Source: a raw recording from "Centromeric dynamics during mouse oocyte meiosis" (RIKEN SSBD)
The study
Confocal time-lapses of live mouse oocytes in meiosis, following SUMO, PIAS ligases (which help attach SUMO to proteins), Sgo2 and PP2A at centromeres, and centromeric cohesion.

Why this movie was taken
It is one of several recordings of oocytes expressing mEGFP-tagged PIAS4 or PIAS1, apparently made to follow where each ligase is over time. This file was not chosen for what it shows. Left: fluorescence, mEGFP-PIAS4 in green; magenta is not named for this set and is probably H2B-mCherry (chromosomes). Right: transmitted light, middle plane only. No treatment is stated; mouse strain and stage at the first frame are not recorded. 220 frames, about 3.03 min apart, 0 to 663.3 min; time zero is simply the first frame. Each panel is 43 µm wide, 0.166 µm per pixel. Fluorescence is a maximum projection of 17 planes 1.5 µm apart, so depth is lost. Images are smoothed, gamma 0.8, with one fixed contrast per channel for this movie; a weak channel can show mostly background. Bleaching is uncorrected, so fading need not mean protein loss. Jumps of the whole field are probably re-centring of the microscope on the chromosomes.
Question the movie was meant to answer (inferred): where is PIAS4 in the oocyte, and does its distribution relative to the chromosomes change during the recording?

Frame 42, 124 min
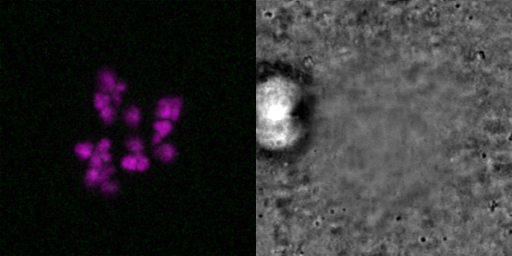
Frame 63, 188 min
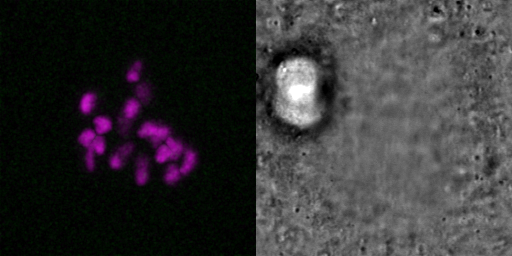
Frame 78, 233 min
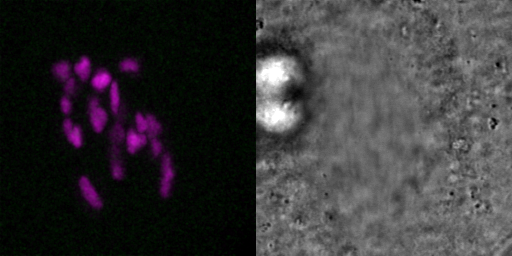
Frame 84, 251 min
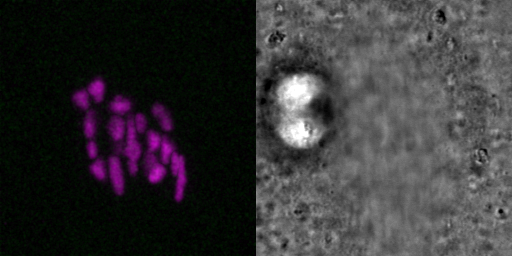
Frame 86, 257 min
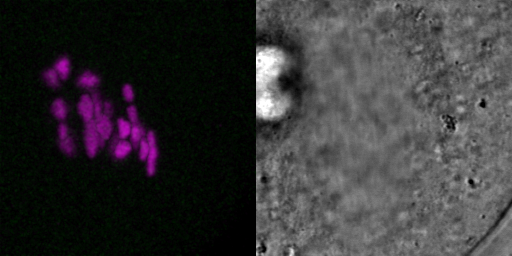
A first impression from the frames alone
A small chromosomal PIAS4 pool outlasts nuclear breakdown and decays over hours. Seen: bulk mEGFP-PIAS4 leaves nucleoplasm and chromatin within about ten minutes from 33 min. Per the notes, a few per cent stays on bivalents at 3-4 times the cytoplasm (58-88 min) and falls to about 1.6 times by 260-285 min, while the H2B signal does not fall. Inference: there are two PIAS4 populations, one exchanging quickly and one bound tightly, perhaps to SUMO-modified chromatin proteins. The pool is invisible in the overlay, so it is easily missed. Overexpression could create it.

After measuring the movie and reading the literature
Some PIAS4 stays on chromosomes after nuclear breakdown
In three of three mouse egg cells, when the nucleus dissolved nearly all of the tagged SUMO ligase PIAS4 dispersed, but about 2–6 per cent of the chromosome signal stayed on the condensed chromosomes, fell further over two to four hours, and rose again later.

First, what could not be tested: whether the protein exchanges, whether SUMO holds it, whether untagged PIAS4 does the same, and true spectral unmixing. None can be done on these movies, so mechanism stays open.

PIAS4 attaches SUMO to proteins. In the prophase nucleus mEGFP-PIAS4 is abundant on chromatin. At nuclear breakdown it disperses, and the overlay makes it look as if none is left. The first reader noticed that some is.

That holds. Green on chromatin halves by 39 min and is nearly gone by 42 min; about 2% of the chromosomal excess remains, visible on the bivalents once brightened. It stands 2.6–3.6 times above cytoplasm at 48–91 min and 1.56 times at 285 min; the absolute excess falls from 6.1 to 2.1 while H2B stays level. Masks moved off chromosomes give almost nothing. All three PIAS4 oocytes behave this way. Of three PIAS1 oocytes, one shows no residual, one is at floor by 60–90 min, and one has a clear residual that is gone by two hours. A short-lived residual is therefore not special to PIAS4; a lasting one was seen only there.

The movies are maximum projections with the black level clipped. Simulated stacks with a constant bound pool do not reproduce the fall in any oocyte, so projection did not create it. They do shrink it: the bound pool falls about 1.5–2.8 fold, and bound per free 1.6–4 fold, less than the raw ratios suggest.

The reader missed a later rise, in three of three, including one oocyte that never divides. Over 300–600 min it goes with growing cytoplasmic PIAS4 (r 0.91–0.94), but within 300–460 min the two are uncoupled in two of three, which speaks against simple proportional binding.

I favour, narrowly, one exchangeable population whose affinity for chromosomes drops during prometaphase I. The reader's tightly bound class, leaking with a half-life of 26–49 min, is nearly as likely, and the oocyte that retains most (L9) favours it. Bleaching of a stationary pool is a smaller possibility. Comparison with the intact nucleus does not settle it, since the three cells disagree in direction.

The nearest account I opened is a review stating that PIASy concentrates on mitotic chromosomes in Xenopus extract while most other PIAS proteins do not. What is left as new is the time course in live mouse oocytes. The source paper could not be read, and its Figure S1A may show it. A real, repeatable, modest result.

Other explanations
1. The reader's two classes, with a tightly bound one released slowly (about 35%). For: single-exponential decay to a plateau, half-life 26–49 min; excess retention in L9; no coupling to cytoplasm at 300–460 min in 2 of 3. Against: main keeps less than its GV ratio predicts; the late rise needs an added process. Needs FRAP.
2. Bleaching of a non-exchanging pool while fresh cytoplasmic protein accumulates (about 12%). For: bleaching uncorrected; loss restricted to the bound pool. Against: main's slope falls little in 40–90 min (0.094 to 0.088) then quickly; GV green sum does not fall in 36 min in main and L9, though import could hide bleaching. In L8 the fall starts at once, as bleaching would.
3. H2B bleed-through (under 3% for the early pool). Against: green/H2B changes 2.7–3.2 fold while H2B does not fall; PIAS1 mid-prometaphase slopes are only about 0.004–0.015 (L7, L14) and −0.03 to 0.01 (L12). Gains differ per movie, so some of the plateau and late rise, when H2B brightens, could be bleed-through.
4. Projection, focus, crowding or clipping: cannot make the fall but inflates its size; it may shape part of the late rise (about 5%).
5. Overexpression creating the pool: untested, not excluded.

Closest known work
Nearest: PMC2265688 (review, opened): PIASy (PIAS4) concentrates on mitotic chromosomes in Xenopus egg extract; PIASx-alpha less, other PIAS proteins not recruited. Same: M-phase chromosomal PIAS4, lasting longer than PIAS1. Left as new: the live time course in mouse oocytes, with a fall in prometaphase I and a later rise.
- PMC3474960 (review, opened): PIASy N-terminus binds Rod/Zw10 at kinetochores. Different: kinetochore site, not a broad signal.
- PMC6826278 (opened): endogenous PIASy in mouse oocytes, nuclear at GV, some cytoplasmic, protein increasing in maturation. MII was stained; passages read do not describe chromosomal signal in meiosis I.
- PMC6679583 (opened): live GFP::GEI-17 (worm PIAS) in oocyte meiosis I. Different: pattern like SUMO, in midbivalent ring and central spindle, peaking in early anaphase.
- PMC4268692 (opened): GEI-17 at the metaphase plate in worm embryos; stained, mitosis.
- PMC1762334 (opened): PIASgamma depletion in human cells; no localisation time course in passages read.

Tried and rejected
- Bleed-through as the whole early signal: rejected by the changing green/H2B ratio and the PIAS1 oocytes.
- Mask bias: shifted masks near zero.
- Projection making the fall: rejected in all 30 simulated settings, but they cut my first affinity estimate of 3–5 fold to 1.6–4 fold. The simulation is simplified (Poisson noise, assumed depth profile and smoothing, misfit 0.04–0.22).
- A pool that only decays: rejected, it rises later in 3 of 3.
- Rise caused only by anaphase: main rises before it; L9 rises without dividing.
- My earlier claim that the later rise is simply proportional to cytoplasm: withdrawn.
- 'PIAS4 much more than PIAS1' at all times: withdrawn. After anaphase PIAS1 returns strongly in 2 of 3 (slopes 0.10 L7, 0.88 L14 at 560–650 min).
- L12 has a bright background, so a weak excess could be missed.
- Searches ran out at a check.

